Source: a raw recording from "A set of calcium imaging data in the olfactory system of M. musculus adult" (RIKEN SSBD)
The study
The authors use in vivo two-photon GCaMP imaging at several stages of the adult mouse olfactory system to compare activity during nasal airflow with activity during odors at several dilutions.

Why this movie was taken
It is one trial of a concentration series with amyl acetate, ethyl hexanoate and blank trials. Here the odor is ethyl hexanoate 1:100 (from the file label). The mouse is living and tracheotomized, with artificial sniffing, one cycle per 0.6 s (inferred). GCaMP3 (brighter when calcium rises) reports mitral/tufted cells of the olfactory bulb, probably their dendrites in glomeruli (inferred). Both panels show the same 501 x 24 µm strip, 0.66 µm per displayed pixel. Top: fluorescence in gray. Bottom: dF/F against the mean of 48-53 s, blurred by 4 µm: black no change, red +30%, yellow +80%, white +150% or more, blue -25%, cyan -50%. 198 frames, 0.111 s apart, each the mean of 3 scans, cover 48.0-69.8 s of a 73 s recording. Stimulus times are not recorded; odor onset near 55 s is inferred from other trials in the series, and its end is unknown. No motion or bleaching correction; no breathing trace.

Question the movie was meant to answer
Does calcium in mitral/tufted cells change around odor delivery, and if so where along the strip, in which direction, when, and in what relation to the sniff cycle?

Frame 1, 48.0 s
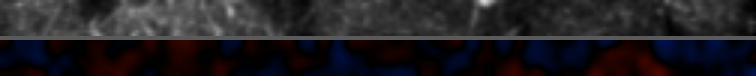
Mitral and tufted cells, the output neurons of the olfactory bulb, appear here most likely through their dendritic tufts. The strip's textured GCaMP3 neuropil falls into patches roughly 100 µm or more across, separated by darker gaps, which fits neighbouring glomeruli with unlabelled periglomerular cells or vessels between them. A very bright spot with a thin process leading from it may be a labelled soma or a thick dendrite; one narrow strip cannot settle which.

In each glomerulus, sensory axons carrying one receptor type release glutamate onto these tufts, while local interneurons inhibit both the axon terminals and the tufts. Calcium can therefore rise with excitation or fall when ongoing activity is suppressed. Nasal airflow alone can also drive some sensory neurons, probably through their mechanosensitivity, so artificial sniffing every 0.6 s may already pace the cells. The experiment asks how ethyl hexanoate at 1:100 changes that airflow-driven state, and in which glomeruli.

The cells now appear to be in their pre-odor state: calcium sits near its baseline mean, with only weak, patchy rises and dips. The broadest faint rise lies in one patch of neuropil beyond the bright spot. It could be sniff-related or spontaneous activity, but a single frame cannot separate these from noise or slight tissue movement.

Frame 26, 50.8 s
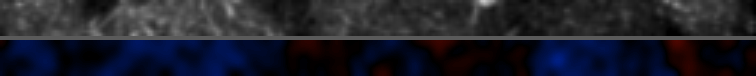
Before the inferred odor onset, the tufts are already active: calcium rises and falls in whole patches of neuropil, by roughly 10-20%, and now sits below baseline in two of them. The large bright patch dips at 48.4 s, recovers, rises at 49.3 and 49.9 s, then dips again at 50.3 and 50.8 s. The far patch, past the bright spot, is often opposite: up at 48.4 s and down at 49.3 and 49.9 s. The neuropil between the large patch and the bright spot changes less.

Folded onto the inferred 0.6 s cycle, these samples fit sniff-locked activity, with the far patch peaking later. This strengthens the airflow explanation. Each glomerulus probably receives its own mix of airflow-driven excitation and local inhibition, giving it its own sniff phase. Opposite signs argue against a uniform brightness change, though breathing-linked tissue movement could still contribute. The resting state is therefore rhythmic rather than flat.

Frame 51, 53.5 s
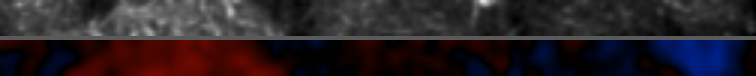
The mitral and tufted cells still follow the airflow rhythm before the inferred odor onset, and each patch of tufts has its own phase. The large bright patch is high at 51.2 s, weakens by 52.2 s, falls lowest at 52.6 s, and is high again at 53.5 s. Folded onto the inferred 0.6 s sniff, these samples trace one smooth rise and fall of roughly 10% either side of baseline. They are therefore phases of many sniffs, not one slow wave.

The earlier "far patch" needs splitting: the neuropil just past the bright spot follows the large patch almost in step, about 0.05 s later and less strongly, whereas the farthest patch lags it by about 0.2 s, a third of a sniff. That lag is why it rises at 52.6 s and dips at 53.5 s.

Airflow probably excites sensory inputs to these glomeruli differently, while interneurons delay or suppress some outputs. Mitral and tufted cells also differ in how soon they fire after an inhalation, although their timing overlaps broadly (PMC6597857). GCaMP3's slow decay probably blunts the true modulation. Sideways tissue movement in step with the sniff is far too small to matter, though focus movement remains possible. No sustained change has begun.

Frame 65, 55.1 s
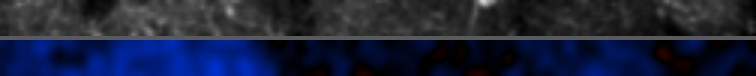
The mitral and tufted cells are still following the airflow rhythm, and no odor response stands out yet. Within one inferred sniff, the large patch of tufts is about 8% above baseline at 54.1 s, slightly below at 54.3 s and about 9% below at 54.5 s. Its dip at 55.1 s, near the inferred odor onset, falls at the sniff phase where it was already low and is only slightly deeper than earlier troughs, so it is not evidence of odor-evoked inhibition.

The neuropil just past the bright spot is still slightly up at 54.3 s, after the large patch has fallen, which fits its small delay, well under 0.1 s when many sniffs are pooled. The farthest patch is less regular: it dips at 53.5 and 54.1 s, returns only near baseline at 53.8 s, and is low with the large patch at 54.5 s. Its average has sunk by about 5% since 53 s, so its airflow drive, or local inhibition, probably drifts between sniffs.

The large patch's fall is fast for slow-decaying GCaMP3, so breathing-linked focus movement may contribute alongside calcium.

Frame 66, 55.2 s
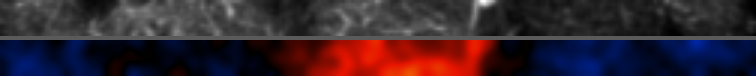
Mitral and tufted cells between the large patch and the bright spot have abruptly become active, in what is probably the first odor response. Their neuropil goes from near or just below baseline to roughly +20-35% within 0.11 s. This region changed little with airflow alone, by only about 2% either way, and the rise exceeds every earlier sniff fluctuation.

Ethyl hexanoate has probably reached sensory neurons whose axons converge here, and their glutamate release depolarizes the tufts, letting calcium in. The active zone spans about 120 µm and stops sharply near the bright spot, which fits one large glomerulus or two adjoining ones. The same dendritic texture brightens in place, so tissue movement is an unlikely explanation.

The large patch merely recovers from its trough to near baseline, as its sniff phase predicts, so the response starts as the airflow-driven rise begins. The neuropil past the bright spot and the farthest patch are modestly below baseline, still within their earlier range, so lateral inhibition is not yet shown.

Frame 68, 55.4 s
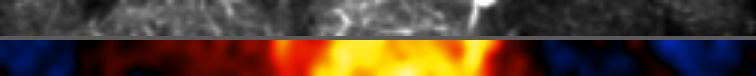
The mitral and tufted cells between the large patch and the bright spot are firming up their response. Calcium in their tufts climbs to roughly +60% at 55.3 s and +80% at 55.4 s, with the second step smaller. Continued sensory glutamate release probably keeps these tufts depolarized while slow GCaMP3 integrates the calcium entry. The thin process beside the bright spot rises slightly more, so it may be a dendrite serving this glomerulus.

The dim gap next to the large patch now reaches about +30-50%, with its own weak maximum at the far edge. Spillover of light from the active tufts would fade with distance, so a separate responding dendrite or small piece of another glomerulus is likelier. Its true change is probably larger, because the detector's fixed offset dilutes dF/F most where resting fluorescence is low.

The large patch rises only about 10%, as expected at its sniff peak, so it shows no clear odor response. The outermost neuropil, which normally rises with it, stays about 6% low and misses this sniff peak. The farthest patch remains slightly low, within its earlier range, leaving lateral inhibition unproven.

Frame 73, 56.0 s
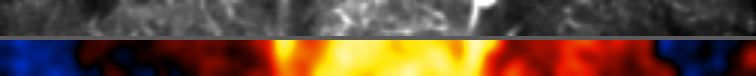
Mitral and tufted cells beyond the bright spot now join the response, about one sniff after the first zone. Their tufts stay slightly below baseline until 55.7 s, reach about +12% at 55.9 s and +20-25% at 56.0 s, with the strongest part at +30-35%, exceeding their airflow rhythm. The rise peaks well away from the first zone and its fine processes brighten in place, so spilled light is unlikely. These glomeruli probably receive less ethyl hexanoate-sensitive input and need another inhalation, or early inhibition delays them.

The first zone dips to about +80% at 55.6 s and reaches +95-100% by 55.9 s, probably because renewed input meets GCaMP3's slow decay. The separate spot across the dim gap strengthens to about +70%.

The large patch dips at 55.6 s and recovers by 55.9 s, keeping its sniff rhythm. The neuropil beyond its outer edge instead stays 6-13% low for a whole sniff, and its airflow swing shrinks to about a quarter, which points to early suppression of its airflow drive. The farthest patch is also about 10% low, but it dips as much at this time in a blank trial, so that is no evidence of an odor effect.

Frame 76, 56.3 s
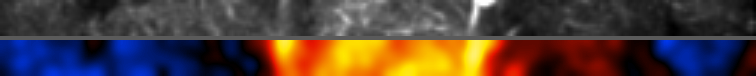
The mitral and tufted cells have passed the first peak of their odor response, and their calcium now falls in step with the sniff. The first zone drops from about +93% at 56.0 s to +63% at 56.2 s, then stops falling for now. The later zone beyond the bright spot falls from about +23% to about +9%, while the spot across the dim gap weakens less. Sensory glutamate release probably ebbs between inhalations, and local inhibition may trim the tufts' firing.

The large patch swings from about 7% above baseline to 7% below, at its expected trough, so this is not clear odor inhibition. The outermost neuropil has now stayed 6-14% low for almost two sniffs with little rhythm, strengthening the case that odor suppresses its airflow-driven activity. The farthest patch is low too, but it behaves the same without odor.

The drops are unequal: roughly 15% of brightness in the first zone and 12% in the large patch, but only about 3% in the outermost neuropil. With sideways movement well below a micron, calcium rather than tissue motion probably dominates, though a small breathing-linked focus shift is not excluded.

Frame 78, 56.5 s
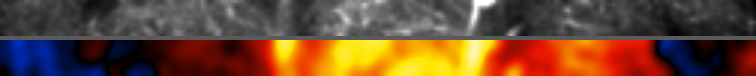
The mitral and tufted cells are entering another sniff-timed burst of odor-driven activity, and the later zone beyond the bright spot gains most. Its tufts rise from about +10-20% to +20-30% at 56.4 s and +30-55% at 56.5 s, already above their previous peak. The first zone regains about +75-90%, mainly by 56.4 s, then levels off, so the later zone still lags by roughly 0.1 s.

The next inhalation has probably renewed sensory glutamate release. Growth in the later zone could reflect rising odor concentration in the nose, stronger recruitment of weakly sensitive inputs, or new calcium adding to GCaMP3's slow tail. Near saturation or local inhibition may limit the first zone.

The large patch recovers to roughly +5-15%, keeping its airflow rhythm. The outermost neuropil stays low, but the farthest patch moves partly back toward baseline, weakening the case for steady suppression there. Such unequal changes make a uniform focus shift an insufficient explanation.

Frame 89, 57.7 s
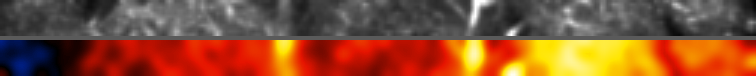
The odor response is shifting between glomeruli: the first zone's mitral and tufted cells lose calcium while the zone beyond the bright spot builds in sniff-timed steps. The first zone falls from about +75% to +25-30%, mostly by 57.5 s. The later zone ebbs to about +30% at 57.0 s, reaches +60% at 57.3 s, dips, then jumps to about +85% at 57.7 s. The farthest patch, low until 57.0 s, rises weakly at 57.2-57.3 s and then to about +45%.

Opposite trends argue against a focus shift or simple odor removal. Strongly driven sensory neurons probably adapt or fail to sustain firing, and interneurons may suppress the first zone, while less sensitive inputs are recruited over successive inhalations. In other mice, raising odor concentration made glutamate input adapt strongly in some glomeruli and build up with repeated inhalations in others (PMC8059884).

The large patch keeps its rhythm, but its +24-26% is about twice any earlier sniff peak, so it is starting to join the odor response too. The outermost neuropil remains 6-15% low until 57.6 s. The thin process stays near or above +100% as the first zone fades, so my suggestion that it serves that glomerulus is weakened.

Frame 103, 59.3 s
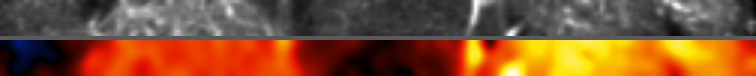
Mitral and tufted cells of the large patch now build a full odor response, which began about 2.4 s after the first zone's. Calcium in their tufts still rides the sniff, but the troughs climb from about +14% at 58.0 s to +25% at 58.5 s and +28% at 59.2 s, while peaks reach +45%, far beyond the airflow rhythm.

The first zone sinks smoothly to below +10% and nearly loses its sniff ripple, while the zone beyond the bright spot swings between about +70 and +110% and the farthest patch between about +55 and +90%. At 58.5 and 59.1 s the farthest patch is high as the large patch ebbs; at 58.7 and 59.3 s this reverses, so a focus shift cannot explain both.

Odor is probably still arriving, so sensory adaptation or interneuron inhibition could silence the first zone. Late recruitment may reflect accumulating odor or waning inhibition.

The outermost neuropil climbs from about -10% at 58.1 s back to around baseline with its full airflow swing. Its low state lasted about 3 s from odor onset and did not occur in a blank trial, so it was probably early odor-evoked suppression that has now lifted.

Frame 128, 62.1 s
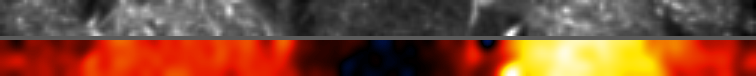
The mitral and tufted cells are still rearranging their response glomerulus by glomerulus. The farthest patch has passed its peak and is silencing: its sniff peaks reach about +80-90% at 59.6-60.2 s but only about +35% at 62.1 s. The neighbouring zone beyond the bright spot still peaks near +105%, dipping to about +75% between sniffs. As 59.7 and 62.1 s fall at similar inferred sniff phases, this is more than rhythm, and the sharp border now between them indicates separate glomeruli.

The zone beyond the bright spot peaks at 60.2 and 62.1 s, while the large patch is highest at 60.6 and 61.2 s, so each keeps its own sniff phase. The outermost neuropil rises slowly to average about +15%, its airflow swing intact. The first zone settles within a few percent of baseline, but its sniff ripple falls to a tenth of its pre-odor size, so its cells are quieter than at rest despite a similar mean. The thin process fades to about +25%.

Sensory adaptation or interneuron inhibition could silence some outputs while others persist. In blank and amyl acetate trials of this series, calcium steps at about 61-62 s suggest that odor delivery ends there; slow clearance could then sustain the most sensitive inputs here.

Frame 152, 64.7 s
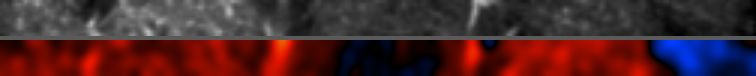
The mitral and tufted cells are now winding down their odor responses, and those of the farthest patch fall below their pre-odor activity. Its tufts slide from about +35% to zero by 63.6 s, then to about -15% by 64.3-64.7 s, with its core near -20%, deeper than earlier dips in this trial and lasting longer than a sniff. Its sniff rhythm disappears as well, from about 5% either way before odor to under 1%. With the baseline set during airflow, this fits loss of ongoing airflow-driven activity. In other mice, suppressed calcium in these dendrites was nearly always matched by reduced glutamate input (PMC8059884), so adapted or inhibited sensory terminals are the likelier cause here than inhibition of the tufts alone. The sharp border with the still-positive neighbour, and the lost rhythm, argue against bleaching or a uniform focus shift.

The zone beyond the bright spot drops from about +95% at 62.5 s to +35-40% at 64.3 s, roughly the same inferred sniff phase, so this is decay beyond rhythm. The large patch outlasts it, peaking near +50% at 62.9 s before ebbing to about +14%, while the outermost neuropil keeps pulsing between about +15 and +30%. The first zone stays at baseline.

Odor has probably ended by now, which may explain the shared decline.

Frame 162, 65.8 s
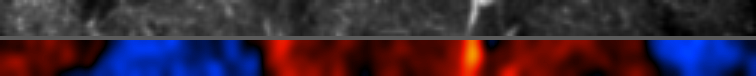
The mitral and tufted cells of the large patch now swing from odor excitation to suppression, as those of the farthest patch did about 1.3 s earlier. Their tufts fall from about +11% at 64.8 s to slightly below baseline by 65.0 s, hover there for a sniff, then sink to about -15% at 65.8 s. Even around 65.5-65.6 s, near their usual peak phase, they stay negative, and their sniff swing has shrunk to about half its pre-odor size, so this exceeds a rhythmic trough. The farthest patch remains at about -15 to -18%, with almost no rhythm.

Airflow has probably not stopped: the outermost neuropil still pulses, high at 64.9-65.0 and 65.5-65.6 s, low at 65.3 and 65.8 s, matching the 0.6 s sniff. Lingering interneuron inhibition, adapted sensory input or post-burst hyperpolarization could therefore be silencing selected glomeruli.

The zone beyond the bright spot peaks again near +30%, then decays to about +10%. The first zone starts to creep up in sniff-timed steps from 65.1 s, to about +10%. The thin process rebrightens to about +45% while the tissue hardly moves, so this is probably renewed calcium in that dendrite.

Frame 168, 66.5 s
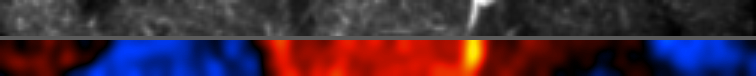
Mitral and tufted cells of the first zone become active again, about 9 s after their odor response collapsed. Calcium in their tufts stays near +10-15% until 66.3 s, then steps to about +20% at 66.4 s and +25-30% at 66.5 s, across the whole territory from the dim gap to the bright spot. The thin process climbs with them to about +80%, which partly restores the idea that it serves this glomerulus.

The other glomeruli do not follow. The large patch and the farthest patch stay suppressed at roughly -15 to -25%, the large patch easing only slightly around 65.9-66.1 s. The zone beyond the bright spot fades toward baseline, and the outermost neuropil pulses to +25-30% at 66.0-66.1 s before ebbing, so airflow probably continues.

A focus shift would hardly respect these borders. The first zone's sensory input may be recovering from adaptation, or its outputs may be escaping inhibition; residual odor or a spontaneous burst is also possible. More sniffs must show whether this lasts.

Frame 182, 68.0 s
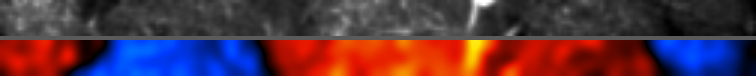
The mitral and tufted cells of the first zone sustain and enlarge their second activation, so it is more than a single burst. Their calcium dips to about +20% at 66.7 s, regains +30% at 67.0 s, and reaches +40-50% at 67.8 s, still half the original odor peak. The part nearer the bright spot gains most, while the edge by the dim gap lags, perhaps because dendrites of separate glomeruli contribute. The thin process dips and recovers with this zone, strengthening their link.

The outermost neuropil peaks at 66.7 s and ebbs at 67.0 s, nearly opposite the first zone, so airflow probably still paces both at different phases. Neuropil beyond the bright spot rises again from about +10% to +20-25% at 68.0 s; one such step could be a sniff peak.

The large and farthest patches remain 20-30% low, so airflow resumes its drive selectively. Recovery from adaptation or release from inhibition could explain the first zone, but so could an odor-offset response; without a recorded odor end, these remain unresolved.

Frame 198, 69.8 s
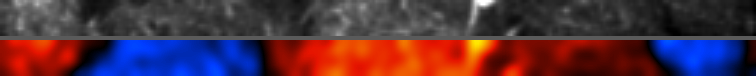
The mitral and tufted cells end the movie in a new sniff-paced state, not back at their pre-odor one. The first zone's second activation has levelled off: its tufts alternate between about +40% (68.6, 69.2, 69.8 s) and +50-55% (68.4, 68.9, 69.5 s), a sniff swing about four times its pre-odor size. The zone beyond the bright spot and the outermost neuropil do the reverse, so the former's rise at 68.0 s was a sniff peak rather than renewed recruitment. These opposite phases argue against a uniform focus shift.

The large and farthest patches stay about 15-24% low at both sniff phases. The large patch keeps only a third of its pre-odor swing and the farthest patch almost none, so their airflow-driven activity itself is reduced for many sniffs, rather than caught in a trough.

Continuing airflow probably drives the first zone through recovered sensory input or reduced inhibition, while inhibition or adapted input holds the other two down. Ethyl hexanoate thus changes these outputs by glomerulus, in sign and timing, around the sniff. If odor ended near 61-62 s, as other trials suggest, this is an after-state of odor exposure; a true offset response and slow odor clearance still cannot be separated.

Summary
Mitral and tufted cells carry the olfactory bulb's output. Their tufts integrate glutamate from sensory axons with inhibition from local interneurons, within what are probably separate glomeruli here. Before odor, from 48 to 55.1 s, calcium in these tufts followed the inferred 0.6 s sniff, by about 10% either way in the large patch and 2-7% elsewhere, with the farthest patch about 0.2 s late. This was probably driven by airflow, since it continues through a blank trial.

At 55.2 s the first zone, between the large patch and the bright spot, jumped to about +25%, then to about +100% within a second, while the outermost neuropil lost its rhythm and sank about 12% for 3 s. The zone beyond the bright spot followed at 55.9-56.0 s and built up sniff by sniff. The first zone collapsed by about 57.7 s, while the farthest patch (from 57.2 s) and the large patch (from 57.6 s) were recruited. These two later crossed below baseline, at 63.6 s and 65.0 s, losing most of their rhythm. The first zone crept up from 65.1 s, stepped up at 66.4 s and reached about +40-55% by the end. Adaptation, inhibition and changing odor concentration could each contribute to this sequence.

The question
Largely answered for this trial. Calcium clearly changes near the inferred odor onset, in a zone-specific way: the 55.2 s frame shows the first zone rising alone, 56.5 s the spread beyond the bright spot, 64.7 s the farthest patch suppressed beside positive neighbours, and 69.8 s two suppressed patches around a reactivated zone. Both signs occur: brief early suppression in the outermost neuropil, and longer suppression after excitation in two patches. The blank trial shows neither the activations nor the large patch's deep loss; its farthest patch does dip by about 12% from 55 to 61.9 s, so this patch's small early dip here is not an odor effect.

The relation to sniffing is supported by phase-locked swings before and during the response, and by different phases between zones. Actual inhalation phase cannot be assigned without a breathing trace. Steps in the blank and amyl acetate trials suggest that odor lasts from about 55 to 61-62 s, but without a valve record, offset and lingering-odor responses stay unresolved.

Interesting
1. The first zone fell silent by about 59 s, probably while odor was still present, and even lost its sniff ripple, then reactivated from 65-66 s. It does the same in three amyl acetate trials, reactivating at about 62 s. This could be recovery from sensory adaptation, release from inhibition, or an odor-offset response. The event is clear; the cause is not. Varying odor duration with a recorded valve signal, while imaging sensory terminals, would separate these.

2. The large and farthest patches went from excitation to about 15-24% below their airflow baseline for several seconds. Their rhythm shrank to a third or almost nothing while the outermost neuropil kept pulsing, so slow drift, bleaching or stopped airflow are poor explanations. In other mice, such suppression mostly accompanies reduced glutamate input (PMC8059884), so adapted or inhibited sensory terminals are likely. Imaging glutamate and calcium together, with airflow pauses and local GABA-receptor block, would test it.

3. Zones were recruited about 0.7 to 2.4 s after the first and kept different sniff phases. Sensitivity to accumulating odor, or waning inhibition, could set the order. I am confident of the order in this trial, and fairly confident of the phases once many sniffs are pooled, despite about five samples per sniff. Faster imaging with a breathing trace, across ethyl hexanoate concentrations, would test whether delays shrink as concentration rises.

